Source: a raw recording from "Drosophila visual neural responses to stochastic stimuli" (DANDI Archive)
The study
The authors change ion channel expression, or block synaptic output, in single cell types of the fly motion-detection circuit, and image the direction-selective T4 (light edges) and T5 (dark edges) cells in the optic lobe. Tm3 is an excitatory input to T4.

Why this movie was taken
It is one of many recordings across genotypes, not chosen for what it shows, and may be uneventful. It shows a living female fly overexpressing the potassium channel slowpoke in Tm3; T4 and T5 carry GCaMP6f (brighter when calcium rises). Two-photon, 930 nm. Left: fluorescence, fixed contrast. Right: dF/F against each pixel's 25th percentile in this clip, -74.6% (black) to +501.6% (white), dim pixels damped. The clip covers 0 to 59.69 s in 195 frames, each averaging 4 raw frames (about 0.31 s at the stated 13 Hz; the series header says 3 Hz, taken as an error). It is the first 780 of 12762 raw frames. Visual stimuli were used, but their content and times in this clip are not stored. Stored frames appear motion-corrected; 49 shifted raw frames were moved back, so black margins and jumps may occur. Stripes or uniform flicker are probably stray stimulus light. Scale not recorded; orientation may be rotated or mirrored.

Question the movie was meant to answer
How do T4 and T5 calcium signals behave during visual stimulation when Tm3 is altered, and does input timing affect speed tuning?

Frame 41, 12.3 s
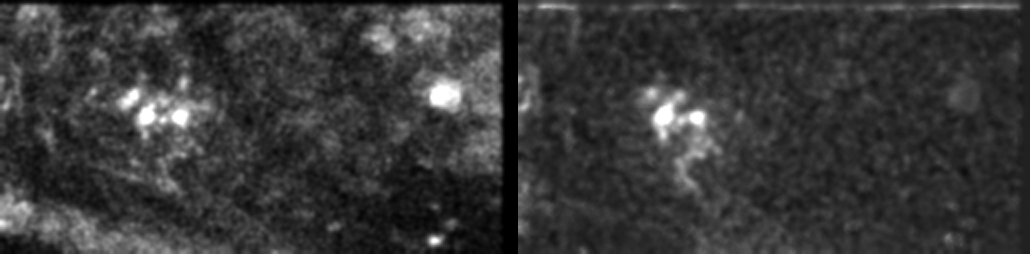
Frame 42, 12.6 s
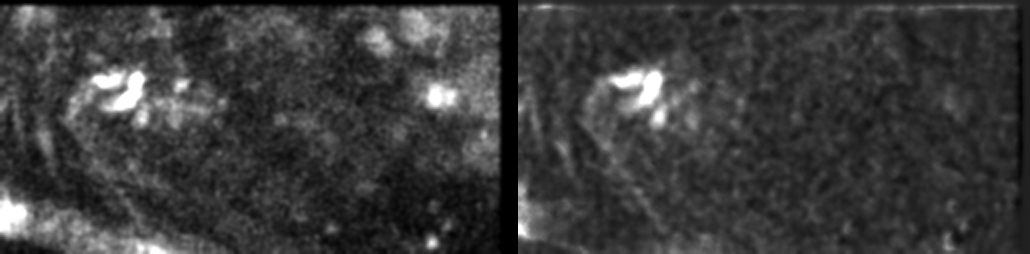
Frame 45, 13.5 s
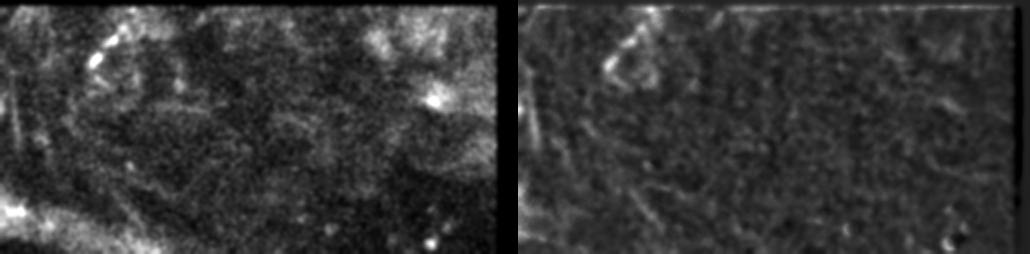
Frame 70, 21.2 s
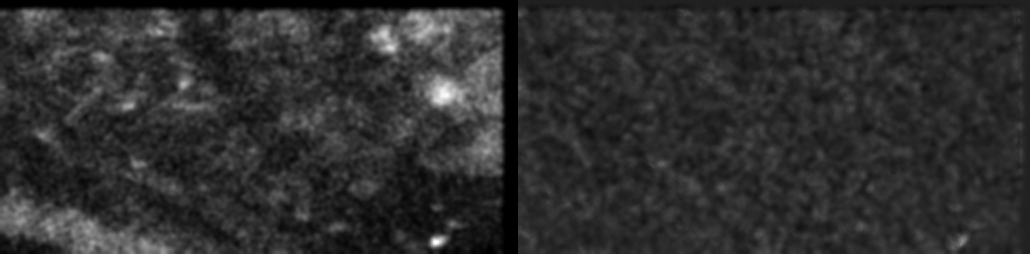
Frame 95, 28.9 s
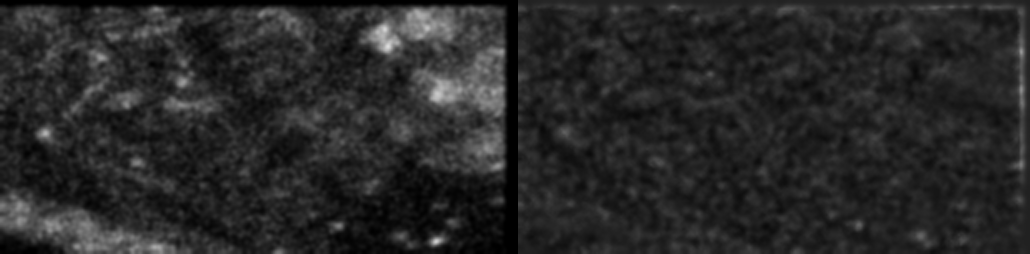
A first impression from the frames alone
The same light-responsive fibre position answers weakly in one pass and strongly in the opposite pass. Seen: a straight fibre in nearly the same place rises weakly at 8.9 to 10.2 s and strongly at 36.9 to 38.5 s. Both occur while the stray screen light rises, but the sweeps run opposite ways. Inference: if it is one fibre, this is a direction preference in a single neurite, probably T4, and a cleaner place to measure Tm3's effect than a mixed bouton cluster. A focus difference or two adjacent fibres could also explain it.

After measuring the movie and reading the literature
One fly nerve fibre may prefer one direction
In a living fly, a thin line that may be one nerve fibre lit up about three and a half times more strongly in the second of two brightenings than in the first, which fits ordinary direction preference of a motion-detecting cell but was seen only once each way.

T4 cells report the direction of moving light edges. The first reader saw a fibre brighten weakly at 8.9-10.2 s and strongly at 36.9-38.5 s, and asked whether this is one neurite's direction preference. The decisive tests, repeat trials, the stimulus log and single-cell labelling, are not available.

The observation holds for 1 fibre in 1 fly, 1 event per pass. A line 8-9 display pixels wide rises at frames 28-35 and 119-129 at one position, within half a native pixel. Peaks are +145 and +483, z 12.6 and 41.9; the area ratio is 3.9. The second is larger in 6 of 6 segments. It shows no clear response in 2 of 2 dark phases. The fibre's resting contrast is steady before and after, so focus is an unlikely main cause, although band contrast did change.

Were the passes opposite? Boutons light from lower right to upper left, then back. An edge retracing its path should give mirrored times. In the Mi4-blocked fly 7 of 11 sites do so (p 0.002), and the fibre falls on the same line, 155-156. Within this fly the other sites do so in 7 of 11, not better than chance (p 0.10). Opposite sweeps are thus likely, not shown.

A stronger second pass everywhere is excluded: 2 of 11 non-fibre clusters answer it at 0.3 of the first, and a parallel fibre 13 pixels away, missed by the first reader, strongly prefers the first.

One cell? Fibre, stub and band average 3.4-3.6 fold, but peak ratio falls from 4.6 to 2.2 along the fibre, a lower cluster gives 1.62 under another filter, and an arc and node join only in pass 2. T4 subtypes sharing a column could run unresolved. I give 70% to direction selectivity at this position and 45% to one cell.

Processing: averaging four raw frames blurs time but cannot make a 3.5-fold difference at one place; optical blur and pixel size can merge neighbours; the excerpt, 780 of 12762 raw frames, removes the repeats that would decide. The shift at frame 160 spoils the third cycle.

Using this fibre to measure Tm3's effect is not supported: no control fibre exists. Direction-selective T4 responses to edges are published for single terminals (PMC13211874), and for processes and dendrites. The source article could not be opened. Real, but ordinary.

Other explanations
1. Two T4 neurites of different subtype in one bundle, one weakly driven in pass 1, another strongly in pass 2: not excluded, about 25%. For: four subtypes per column (PMC7069908); arc and node only in pass 2; ratio changes along the fibre. Against: same line, width 8 and 9 px.
2. Focus or drift as main cause: about 5%. Against: the fibre's own resting ridge is steady, 19.8+-3.3 (frames 16-26), 27.0+-3.4 (112-118), 22.0+-3.4 (131-146); structural correlation between passes 0.90. For: 3 landmarks changed by 9-15% between passes, and the band patch's local contrast rose from 38 to 73 between the quiet periods before the passes, so the band ratio is less safe than the fibre's.
3. Different speed, brightness or adaptation: not excluded but unlikely. Sites with the opposite preference and the mirror in 435 speak against it; the weak mirror in this fly limits that argument.
4. Stray light: rejected; the signal is a narrow line after flank subtraction.
5. Saturation, display, baseline: rejected; left-panel intensities used, 0 clipped pixels in the fibre crop.
6. Tm3 slowpoke effect: untestable; 0 matched control fibres.

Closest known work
Nearest: PMC13211874 (passages opened): GCaMP6f in T4/T5, ON and OFF edges in four directions, single axon-terminal ROIs, preferred and null responses. Same measurement; differs in terminals rather than a connecting fibre, and in C2/C3 block. Left as new: only that the asymmetry is visible in a connecting fibre of a Tm3-slowpoke fly, 1 example; I did not search exhaustively for fibre recordings.
PMC5582866 (passages opened): lobula plate direction index about 0.8 with gratings; here 0.54 (peak) to 0.59 (area), one pass each way.
PMC4978522 (passages opened): single T4 processes in lobula plate layer 3; preferred-direction enhancement and null suppression, apparent motion.
PMC13096777 (passages opened): tuning of T4c dendrites in the medulla, including solitary cells, gratings.
PMC7069908 (passages opened): review; four subtypes per column, T4 prefers ON.

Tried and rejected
Misregistration: repeated unregistered with a wide ROI; asymmetry stays. Confusion with the frame 42-44 fibre: separable by about 13 px. Mirror test within this fly: came out weak (non-fibre p 0.10); stub, arc and band clusters give sums of 166-167, possibly because frame 43-45 neighbour activity enters pass 1. Pixelwise rho in the main movie was only -0.18; 454 and 355 showed no clean relation. Uniform scaling along the fibre: came out against (peak ratio 4.6 to 2.2). Axial profile match: weak event too noisy. One registration script failed on a library argument and was rewritten.

